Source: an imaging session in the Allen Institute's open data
# Inhibitory neurons in visual cortex tell twin gratings apart, and dip after each rewarded change

In the opening stage of a visual task, this mouse saw four motionless gratings: two horizontal and two vertical. Nothing in the lesson made it useful to tell one horizontal grating from its twin, which presumably differed only in where its bars lay. Yet the inhibitory neurons of primary visual cortex responded to the horizontal twins at least as differently as to gratings at right angles, and kept up the difference for as long as the picture stayed on the screen.

This detailed signal rode on a slow cycle. Each time the grating turned and water arrived, most inhibitory cells gave a brief volley. About two thirds of all cells then sank into a lull lasting seconds, deepest in layer 1. When the gratings finally ended, nearly a fifth of the cells rose above any level they had sustained during the task.

## The circuit and the lesson

Cortical inhibition comes from several families of cells. Parvalbumin cells inhibit the cell bodies of excitatory neurons. Somatostatin cells inhibit dendrites and other interneurons. VIP cells mainly inhibit somatostatin cells. Layer 1, just under the surface, has its own interneurons, many marked by the gene Ndnf, which deliver prolonged inhibition to the dendritic tufts where long-range feedback arrives.

In this four-month-old male mouse, inhibitory neurons of all families carried the calcium indicator jGCaMP8s. The recording does not tell the families apart, so every assignment below is a guess. It followed 325 cell bodies in a column 400 µm wide, at eight depths from 32 to 314 µm, about 11 times a second. Here "layer 1" means the 28 cells at 32 µm, although the next level, at 84 µm, may include a few more. Activity is given in units of each cell's own standard deviation (SD) during the task.

The lesson is the opening stage of training in change detection (Garrett et al., 2020, eLife). For 15 minutes a static grating filled the screen. It turned by 90° every 6 to 11 s, 120 times in all, and a drop of water followed 0.12 s later whatever the mouse did.

The gratings stood at four angles. I take 90° and 270° to be horizontal, and 0° and 180° to be vertical. Twins differ by a half turn, which keeps the orientation and presumably moves the light and dark bars. The screen images were not available, so "bar position" is an inference.

The mouse ran on its disc about half the time. It licked within a second of 118 of the 120 changes, typically after 0.35 s, though the water itself may have been its cue. Licking in the two seconds before a change fell from 1.3 to 0.4 licks per second between the first and last quarters. The mouse may have been learning when to lick or simply growing less thirsty, since its first lick after a change came no sooner.

## 1. For horizontal bars, position counts as much as orientation

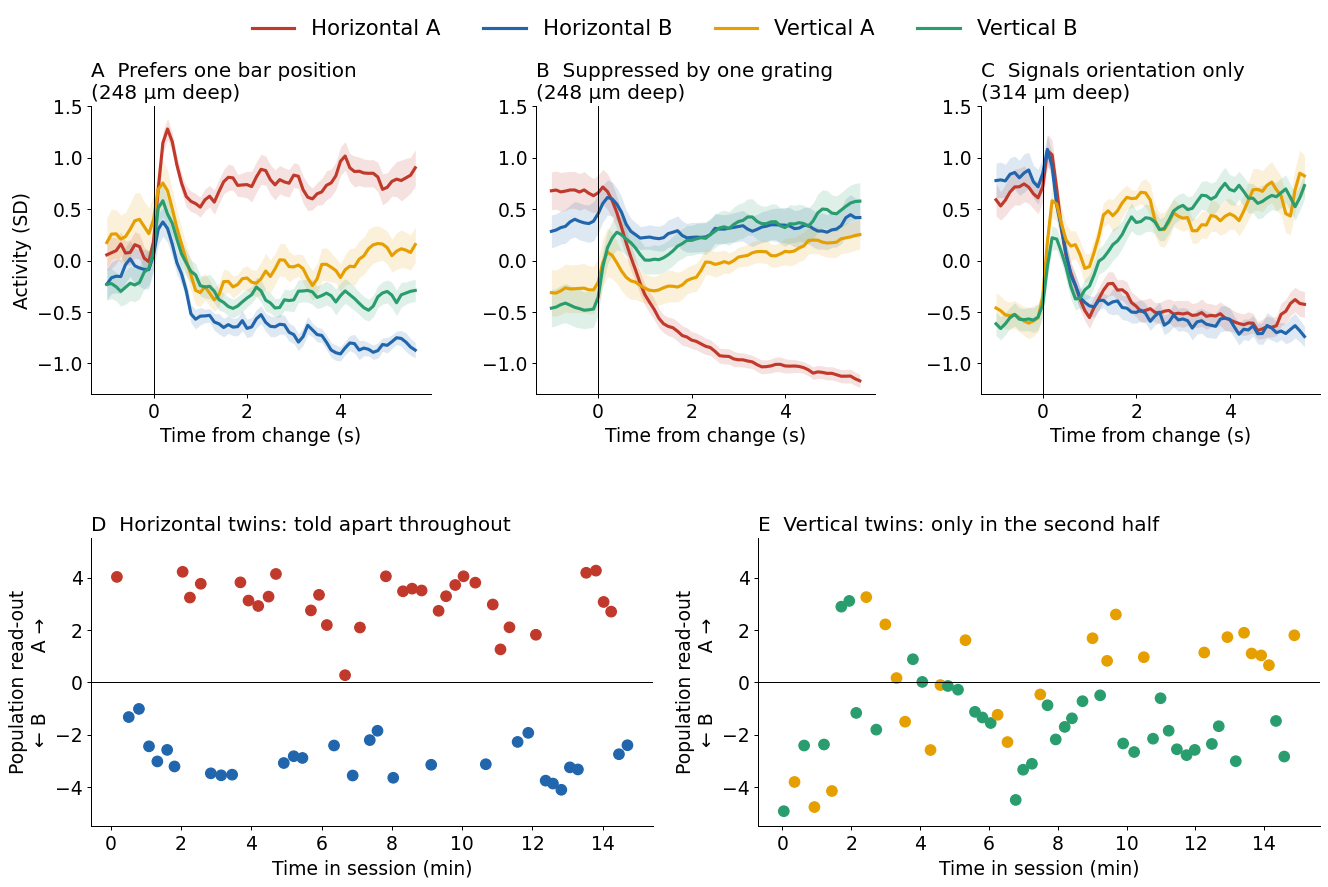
*A–C: three of the most selective cells, averaged for each grating. D, E: the population's verdict on each held-out presentation, coloured by the grating actually shown.*

Between 2 and 5.5 s after a change, 184 cells (57%) distinguished the two horizontal twins, after allowing for running, licking and drift. Shuffled trials typically gave none. By comparison, 130 cells (40%) distinguished horizontal from vertical, and the two counts were about equal (165 and 162) when based on firing estimated from the calcium signal. The twins evoked patterns that differed by 0.49 SD per cell, compared with 0.36 to 0.43 SD for perpendicular gratings.

The population identified the horizontal twin on all 59 held-out presentations, even in the last second before the next change. The mouse's running and licking identified it at chance (49%). Sensitive cells made up 50 to 60% of the upper, middle and deep populations alike. The signal lasted as the image aged, growing from 0.33 SD at half a second to 0.52 SD at five seconds. That growth is probably slow calcium build-up, because the difference in estimated firing peaked at the onset and then held at a lower, steady level.

Individual cells read the image in different ways. One cell at 248 µm was most active for one horizontal grating and least active for its twin, with both vertical gratings in between. Averaged by orientation, it would look almost untuned. Another at the same depth was strongly suppressed by just one of the four gratings. A group of 51 cells signalled orientation with no detectable regard for bar position.

Mouse interneurons are often described as broadly tuned, because many pool input from excitatory neighbours with mixed orientation preferences. Pooling need not erase position, however. Those neighbours view nearly the same spot, and mouse visual cortex contains patches biased towards light or dark (Tring et al., 2022, Nature Communications). An interneuron fed by such a patch would probably report whether a light or a dark bar covers its part of the scene.

## 2. The vertical twins separate reliably only in the second half

The vertical gratings behaved differently. Over the whole session only 40 cells (12%) distinguished them. The population identified 17 of 30 presentations in the first half, no better than guessing, and then 30 of 30 in the second.

The signal emerged gradually. The difference between the vertical twins was undetectable in the first quarter (0.07 SD per cell) and grew through 0.22 and 0.42 to 0.58 SD in the last. Cells' preferences agreed well between the third and last quarters (correlation 0.72), but not between the first and last (−0.15). Horizontal preferences held from first quarter to last (0.65), so the cells were not simply drifting out of focus. Late in the session the mouse ran faster during one vertical twin (11 against 5 cm/s), but the cells also separated the pair on all 21 late presentations in which it was running, when speeds were similar.

This could look like rapid learning, but my guess is that it reflects gaze. Head-fixed mice move their eyes mainly horizontally (Meyer et al., 2020, Current Biology). A sideways shift slides horizontal bars along their own length and changes little, but it can swap light and dark vertical bars on the retina. If gaze settled as the session went on, as the mouse's licking did, a stable vertical signal would appear without any synapse changing.

Eye position was not available, but one sign fits. In the first half, the pattern of activity that would later separate the vertical twins already came and went, with little regard to which twin was shown. It swung about twice as widely between vertical presentations as between horizontal ones, although overall variability was similar for the two.

## 3. The tissue holds a map that single cells barely follow

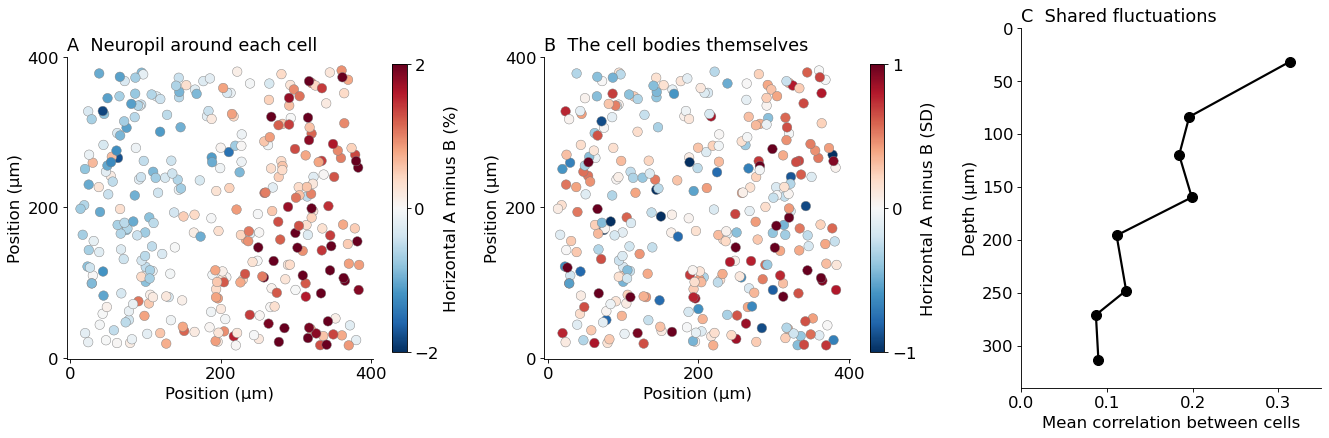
*A, B: preference between the horizontal twins, seen from above with all depths overlaid. C: correlation between cells at each depth, beyond what the stimulus, running and licking explain.*

The neuropil, the mesh of inhibitory axons and dendrites between the cell bodies, showed an orderly preference. In the third of the field at one side, it favoured horizontal grating A at 9% of sites. In the opposite third it did so at 93%. The gradient was faint in layer 1, but pointed the same way, to within 30°, at all seven depths from 84 to 314 µm. This is what one would expect if the cortex's map of visual space carried an imprint of the bars down through the column.

The cell bodies followed this map only loosely. Among selective cells, the share favouring A rose from 49% to 78% across the same distance. A steady gradient accounted for 50% of the variation in neuropil preference but only 3% of the variation among cells, and neighbouring cells often had opposite preferences. The cells' selectivity is therefore not stray light from their surroundings, and it survived complete subtraction of the neuropil signal (185 cells). Probably each cell draws its own sample of light- and dark-driven inputs, and the map emerges only when many processes are averaged.

Unexplained fluctuations also depended little on sideways distance. Cells at the same depth correlated at 0.19 when 15 to 50 µm apart and at 0.14 when more than 300 µm apart. Depth mattered more: pairs in layer 1 correlated at 0.31, and pairs at the two deepest levels at 0.09. Noisier signals at depth explained only a small part of this contrast. It suggests that layer 1 cells share a widespread input, such as arousal, while deeper cells listen to more individual sources.

## 4. A change sets off a fast volley with a repeatable order

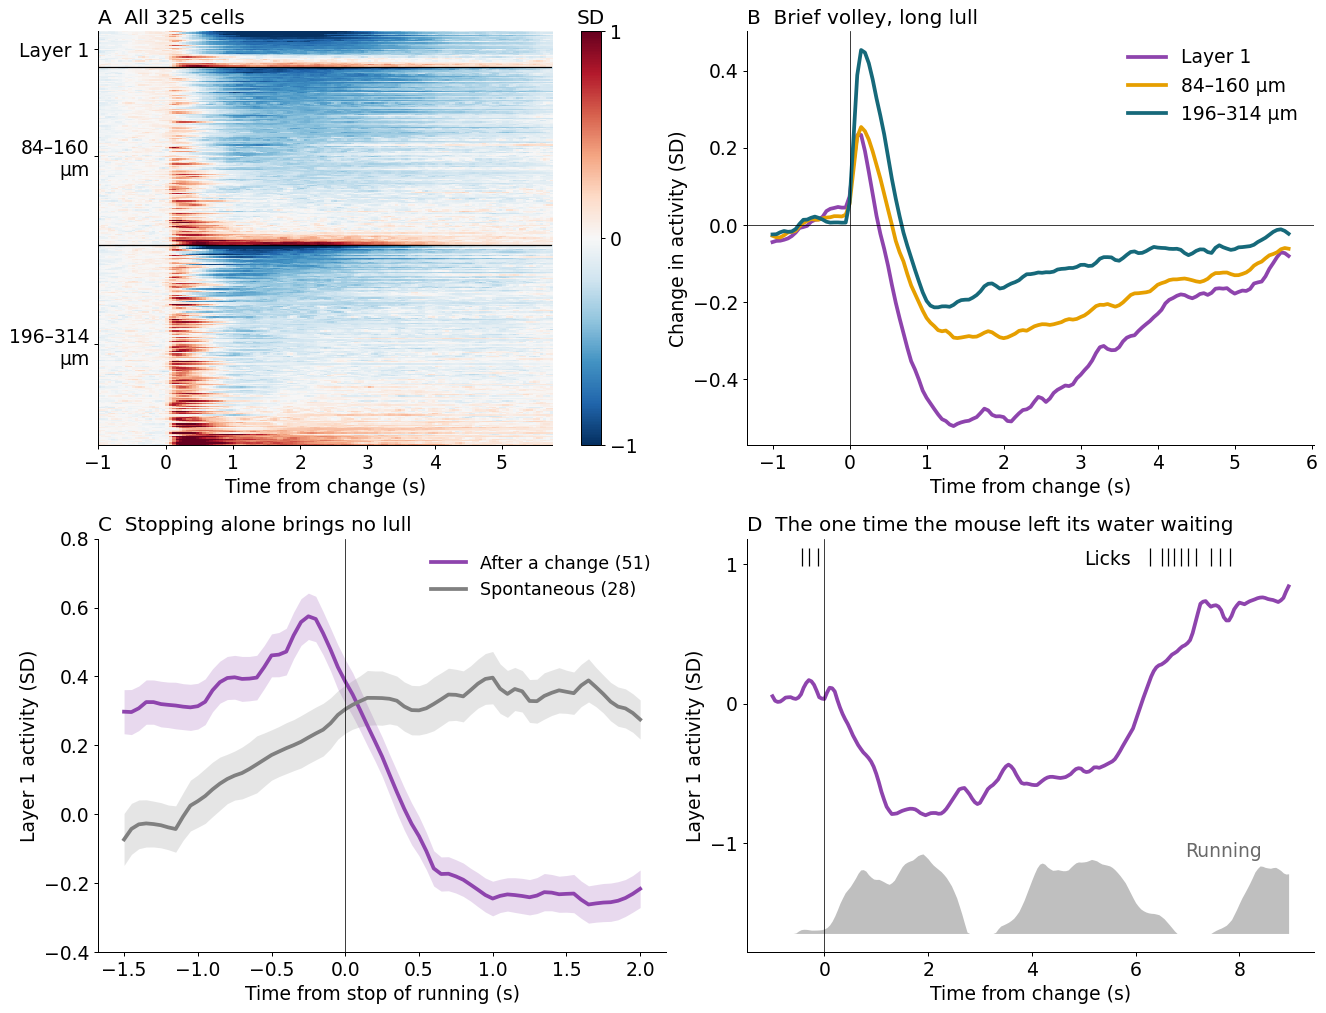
*A, B: activity relative to the second before a change. C: layer 1 around stops in running. D: a single trial on which the mouse did not lick for six seconds.*

Within 0.3 s of a change, 234 cells (72%) increased their activity, or 194 under the stricter neuropil subtraction. The volley recruited 84% of cells at 196 to 314 µm, 61% at 84 to 160 µm and 57% in layer 1. It was about twice as large in the deep group as in the middle one.

Among 142 strong responders, the median cell reached half its peak in about 65 ms, and four fifths did so between 45 and 125 ms, although all these times could be off by a few tens of milliseconds. Most (123) got there before the water could have arrived, so the volley begins as a visual response. Cells kept their order across separate sets of trials (rank correlation 0.70), but that order had nothing to do with depth (−0.02). Each level had its own early and late cells.

The volley was somewhat larger when the mouse was running than when it was still (0.31 and 0.23 SD), and it barely shrank over 120 repetitions. Its speed suggests feedforward excitation. Its strength at depth may reflect parvalbumin cells, which would restrain the excitatory burst that a new image provokes.

## 5. Most inhibitory cells then quieten, above all in layer 1

From 1 to 3 s after the change, 218 cells (67%) were less active than they had been before it. The average fall was 0.48 SD in layer 1, or about 9% of the cells' brightness, against 0.28 SD in the middle group and 0.16 SD in the deep group. It lessened steadily down to 271 µm, then reappeared at the deepest level (0.34 SD).

Layer 1 dropped below its starting level within about 0.35 s. It fell on 107 of the 120 trials and about equally for all four gratings. It then climbed back, more and more slowly, until the next change. The result is a sawtooth, which can be described either as suppression after a change or as a build-up that each change cuts off.

A minority of 32 cells did the reverse and stayed elevated through the lull. They tended to be late in the volley, reaching half their peak at about 100 ms against 55 ms for cells that went on to fall, though longer responses naturally peak later. They seem to be visual cells. They ignored unrewarded licking, and 24 of them lost activity when the gratings ended.

In auditory cortex, somatostatin cells strongly inhibit the Ndnf cells of layer 1 (Abs et al., 2018, Neuron). One guess is that the persistent minority includes somatostatin cells, which hold layer 1 down until their response to the new image wanes. Against a tight link, the persistent cells and the layer 1 cells that fell hardly correlated over the session as a whole (−0.03), where direct opposition would predict a clearly negative value.

The lull also differs from the best-known reward signal in interneurons. Reward activates most VIP cells across the cortex (Szadai et al., 2022, eLife). Such cells could be hidden in the mixture here, but the net effect of a rewarded change was less activity. The sawtooth looks more like the ramps that VIP cells show between familiar images in trained mice (Garrett et al., 2020). Here it appeared at the opening stage of training, within the first twenty trials.

## 6. The lull is more than a pause to drink

Running went with higher activity in 174 cells and lower activity in only 9, in line with earlier work (Pakan et al., 2016, eLife). Since the mouse stopped to drink, the lull might have been merely the loss of that drive.

Several observations say otherwise. Layer 1 fell by 0.61 SD across 51 stops that followed a change, but rose by 0.27 SD across 28 spontaneous stops. It also rose across 19 bouts of unrewarded licking. Both rises probably just continue the usual climb. After a change, running speed had half recovered by 1.6 s, while layer 1 needed about 4 s.

On one trial the mouse ran instead of drinking and did not lick for 6.3 s. Layer 1 still fell by 0.78 SD. It had just recovered when the mouse collected the water, and kept rising as it drank. The 32 persistent cells responded on that trial too.

Behavioural state does matter. On 23 trials when the mouse stayed still throughout, the lull in layer 1 was present but small, 0.19 SD against 0.62 SD on running trials. It started from a lower level and was hardly deeper than at other depths. Running and licking could predict between a quarter and a little over half of the average lull. The very first grating, which came without water, raised layer 1 activity instead, although the mouse also sped up at that moment.

The rewarded change therefore seems to cancel an elevated state of layer 1 that running helps to build. That state might be expectation of water. The lull deepened from 0.41 to 0.60 SD between the first and last quarters as licking between drops declined, but the mouse's running changed as well. Because change and water always came together, this session cannot say which one is the trigger.

## 7. Some cells are most active when the gratings end

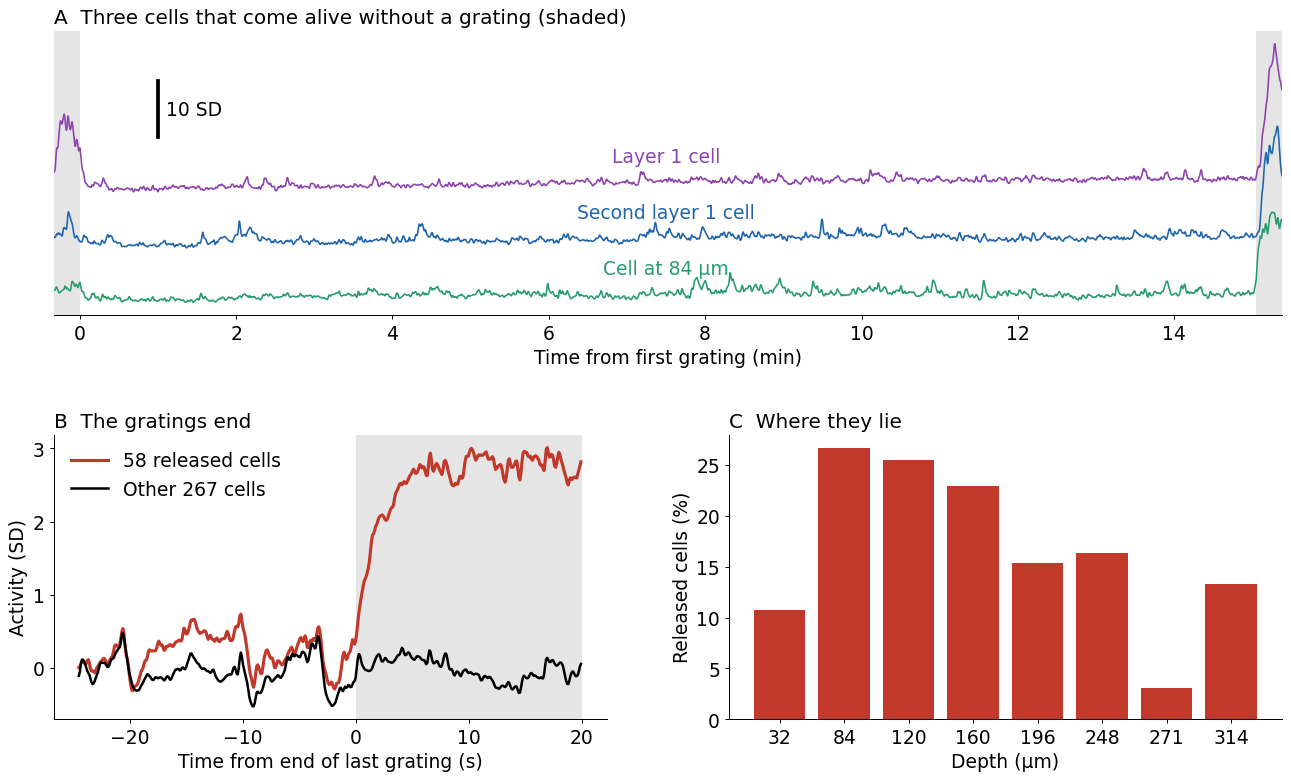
*Shading marks the 20 s before and after the task, when no grating was scheduled and the screen was presumably blank. The red average in B is lifted by the three extreme cells in A.*

After the last grating, 58 cells (18%) sustained more activity than in any equally long stretch of the task. A typical stretch within the task held that record for one cell, and none did for more than 31. These released cells rose halfway in 1.2 s, to a median of 2 SD, and stayed there for the 20 s until the recording ended. They made up 25% of cells at 84 to 160 µm and 12% elsewhere. Another 21 cells fell to their lowest level.

Three cells were extreme, averaging 13 to 17 SD after a quarter of an hour of near silence. Two lay in layer 1 and built up slowly, taking 6 to 7 s to reach half their peak. Their raw brightness nearly doubled while the surrounding tissue brightened by 3%. From the task alone, they would have seemed to be weakly responsive cells.

This was also the mouse's fastest sustained run of the session, at 16 cm/s, but running does not account for the release. When it ran at 15 cm/s in front of a grating, at least 4 s after a change, the same cells reached only 0.2 SD. Nor is the release only a reaction to the water ending. Cells that favoured the blank screen after the task tended to favour it beforehand too (rank correlation 0.51).

VIP cells in the upper layers are known to be suppressed by high-contrast gratings, while somatostatin cells prefer them (Millman et al., 2020, eLife). Many released cells may be VIP cells freed from that suppression, and the extreme pair suggests that some layer 1 cells are held down in a similar way. Release hardly predicted the depth of a cell's lull (rank correlation −0.16), so steady suppression by a pattern and brief suppression after a change look like largely separate influences.

## What this suggests about the circuit

In this one mouse, inhibitory cells carried a lasting and detailed description of a still image, including a feature that had no bearing on reward. Each rewarded change also shifted the balance in depth: deep inhibitory cells surged most, for about half a second, and then superficial ones fell furthest, for several seconds, especially if the mouse had been running. If layer 1 cells release less GABA during that lull, the dendritic tufts of excitatory neurons would be most open to feedback just after the picture changes and water arrives. That would be a useful moment for learning to connect the two. It remains a conjecture, because no excitatory cells were recorded.

